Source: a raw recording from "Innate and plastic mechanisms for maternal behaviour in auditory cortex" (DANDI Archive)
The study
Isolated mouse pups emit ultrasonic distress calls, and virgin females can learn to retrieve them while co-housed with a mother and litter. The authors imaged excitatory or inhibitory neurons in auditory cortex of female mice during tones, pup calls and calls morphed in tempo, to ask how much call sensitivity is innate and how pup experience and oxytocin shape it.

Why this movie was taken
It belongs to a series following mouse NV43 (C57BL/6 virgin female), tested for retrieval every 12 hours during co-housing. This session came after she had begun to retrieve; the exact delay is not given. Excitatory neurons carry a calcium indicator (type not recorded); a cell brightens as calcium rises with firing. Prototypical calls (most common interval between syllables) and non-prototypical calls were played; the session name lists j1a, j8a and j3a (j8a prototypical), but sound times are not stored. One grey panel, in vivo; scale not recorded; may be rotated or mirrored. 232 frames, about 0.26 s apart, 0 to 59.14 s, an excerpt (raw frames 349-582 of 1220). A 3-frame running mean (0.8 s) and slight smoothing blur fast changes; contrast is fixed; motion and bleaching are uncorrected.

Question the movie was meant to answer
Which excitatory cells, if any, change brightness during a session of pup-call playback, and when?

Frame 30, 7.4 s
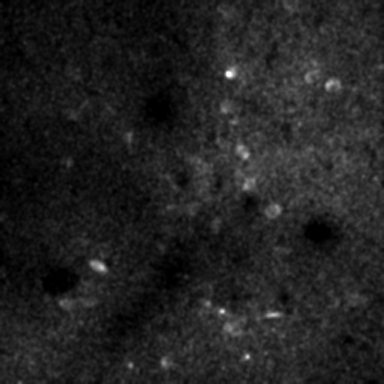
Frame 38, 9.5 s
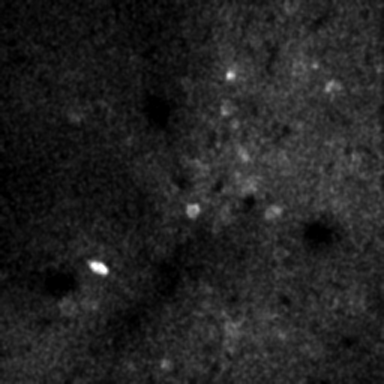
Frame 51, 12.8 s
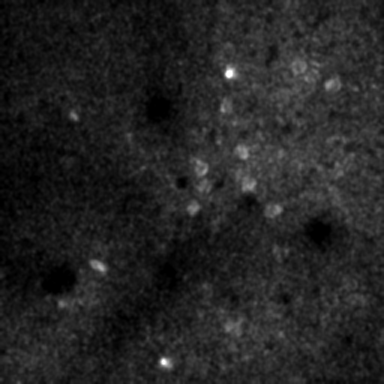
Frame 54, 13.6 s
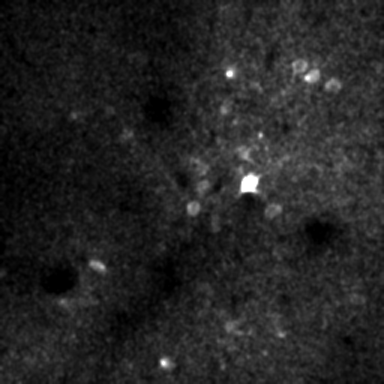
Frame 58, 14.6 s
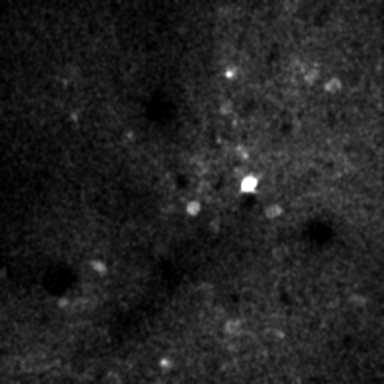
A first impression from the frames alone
Group activations may fall on a roughly 6.7 s grid. Seen: onsets or peaks involving several profiles cluster near 6.5 s (dendrite-like spots; soma above the round one is clear at 6.7 s), 13.3 s (vessel-side neuron and partners), 20.0-20.2 s (somata between and above), 26 s (upper small body; soma above lifts), 33.5-33.8 s (broad activation), 40 s (spots, streak, several somata), 46-47 s (soma above and round soma) and 53.5-54 s (central stack, vessel-side neuron). The spacing is about 6-7.5 s and the notes do not describe it. Inference: a regular sound schedule could entrain sparse, changing subsets of excitatory cells; a slow network or arousal rhythm could do the same. Caution: the grid was chosen after seeing the events, and strong firing near 10, 17, 28.7, 49.9 and 51.7 s lies off it.

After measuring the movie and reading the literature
Few shared firing bursts, regular beat unproven
In one minute of imaging from a mouse's hearing cortex, cells fired together more than chance, but only two of the eight moments said to form a 6.7-second beat passed a strict test, and the beat itself could not be established.

Two tests that would decide this could not be run: comparison with the sound times, which are not stored, and prediction into the unseen raw frames. The one prediction that could be run forward, first half to second, failed (p 0.86).

Auditory cortex cells often fire in loose company, and this minute shows it. Duplicate profiles merged, onsets coincide more than in independently shifted traces. The count of individual events is modest: 2 of the reader's 8 moments, 13.3 and 33.8 s, pass a family-wise test, and 39.9 s sits on the line. Only 33.8 s is robust, passing in 5 of 6 analysis variants. The 20.2 s event passes only a pointwise level at which one or two peaks are expected by chance. The membership changes: the vessel-side soma leads at 13.3 s and joins the soma above and the round soma at 33.8 s, while a lower bright process joins at 39.9 s. The brightest 6.5 s spots are one process, not several cells. Movement and vessel brightness do not explain the events, but surrounding neuropil rises with them (r = 0.39), and regressing it out leaves only 33.8 s family-wise.

Scanned without the reader's times, the merged data prefer 6.7 s in 5 of 6 variants and in every leave-one-out. That is better than pure hindsight. Yet with bursts kept whole and reordered, p over all periods is 0.072-0.300; the strongest profiles prefer 11.2 s (p 0.030); the slots near 46.9 and 53.6 s are empty. Second-half-to-first prediction did succeed (p 0.018), but at 5.7 s. A planted beat is always found when each unit answers one time in five, about half the time at one in ten, so a sparse beat is not excluded.

Processing: the 3-frame running mean plus a 3-frame difference blurs onsets, so cells up to about a second apart may count as together; the shifted traces carry the same blur, and it cannot create a 6.7 s beat. Clipping limits the tallest peaks. The excerpt matters most: 59 s holds about nine cycles.

Synchrony appears in 4 of 5 other movies, a 6.2-7.2 s comb in 0 of 5. One same-mouse recording has a spectral peak near 6.5 s (p 0.025), unsupported by its event times.

The likeliest account is irregular shared activation of known kind: ensembles of variable size occur with and without tones. Sparse response to a repeated sound is a fair second, as population responses can miss trials. The source paper was not readable. The cause is untested and nothing is left that is shown to be new.

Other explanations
1. A sound schedule near 6-7 s with sparse or jittered responses, about 18%. For: 6.7 s preferred in 5 of 6 variants, same-mouse 6.5 s power peak. Against: hold-out failure, empty slots at 46.9 and 53.6 s, 0 of 5 comb repeats; the excerpt holds only about nine cycles.
2. A sound schedule at another interval, e.g. about 11.3 s, about 5%. For: 11.2 s best before merging and in the 18 strongest profiles (p 0.030); pointwise pooled p 0.004. Against: chosen from the plot, pooled whole-range p 0.119.
3. Slow network or arousal rhythm, about 5%. For: synchrony in most movies. Against: no consistent period; no state data.
4. Motion, illumination or out-of-focus neuropil making the group events, about 4%. For: r = 0.39 with neuropil change, and 13.3 s loses family-wise significance after global regression. Against: no relation to movement or vessels, distinct somata at different events, 33.8 s and overall synchrony survive regression.

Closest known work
Nearest: PMC6737089 (passages read), two-photon imaging of pyramidal cells in mouse A1. Same: correlated ensembles of highly variable size, spontaneous and tone-evoked; tones at 4-6 s intervals. Differs: tones, faster imaging, no pup calls, no beat claimed in the passages read. Left as new: nothing established; only the unproven beat.
PMC8186908 (passages read): sound-evoked all-or-none population responses in mouse auditory cortex that miss some trials. Same: would explain gaps in a regular response. Differs: anaesthetised transcranial imaging and slices, pure tone.
PMC8387235 (passages read): pup-call responses in auditory cortex of co-housed virgins rise up to retrieval onset. Differs: single units and photometry; no playback interval found.
PMC13321355 and PMC13431271: passages read, pup-call topic, no periodic group events there.
PMC2214813 (abstract opening only): sparse sound coding in unanaesthetised auditory cortex.

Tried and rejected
Independent circular shifts as the null for a beat: rejected because they break synchrony and also flag 11.6 s in EV06 (p 0.030). Synchrony on unmerged profiles: replaced, because duplicates inflate it. Pointwise 99% events as proof: withdrawn, about 1.6 expected by chance. Neuropil periodicity: best fits 5.3-12.3 s, different in each movie. First ROI threshold gave 165 mostly noise profiles. A common 11.3 s interval: not significant over the whole scan.

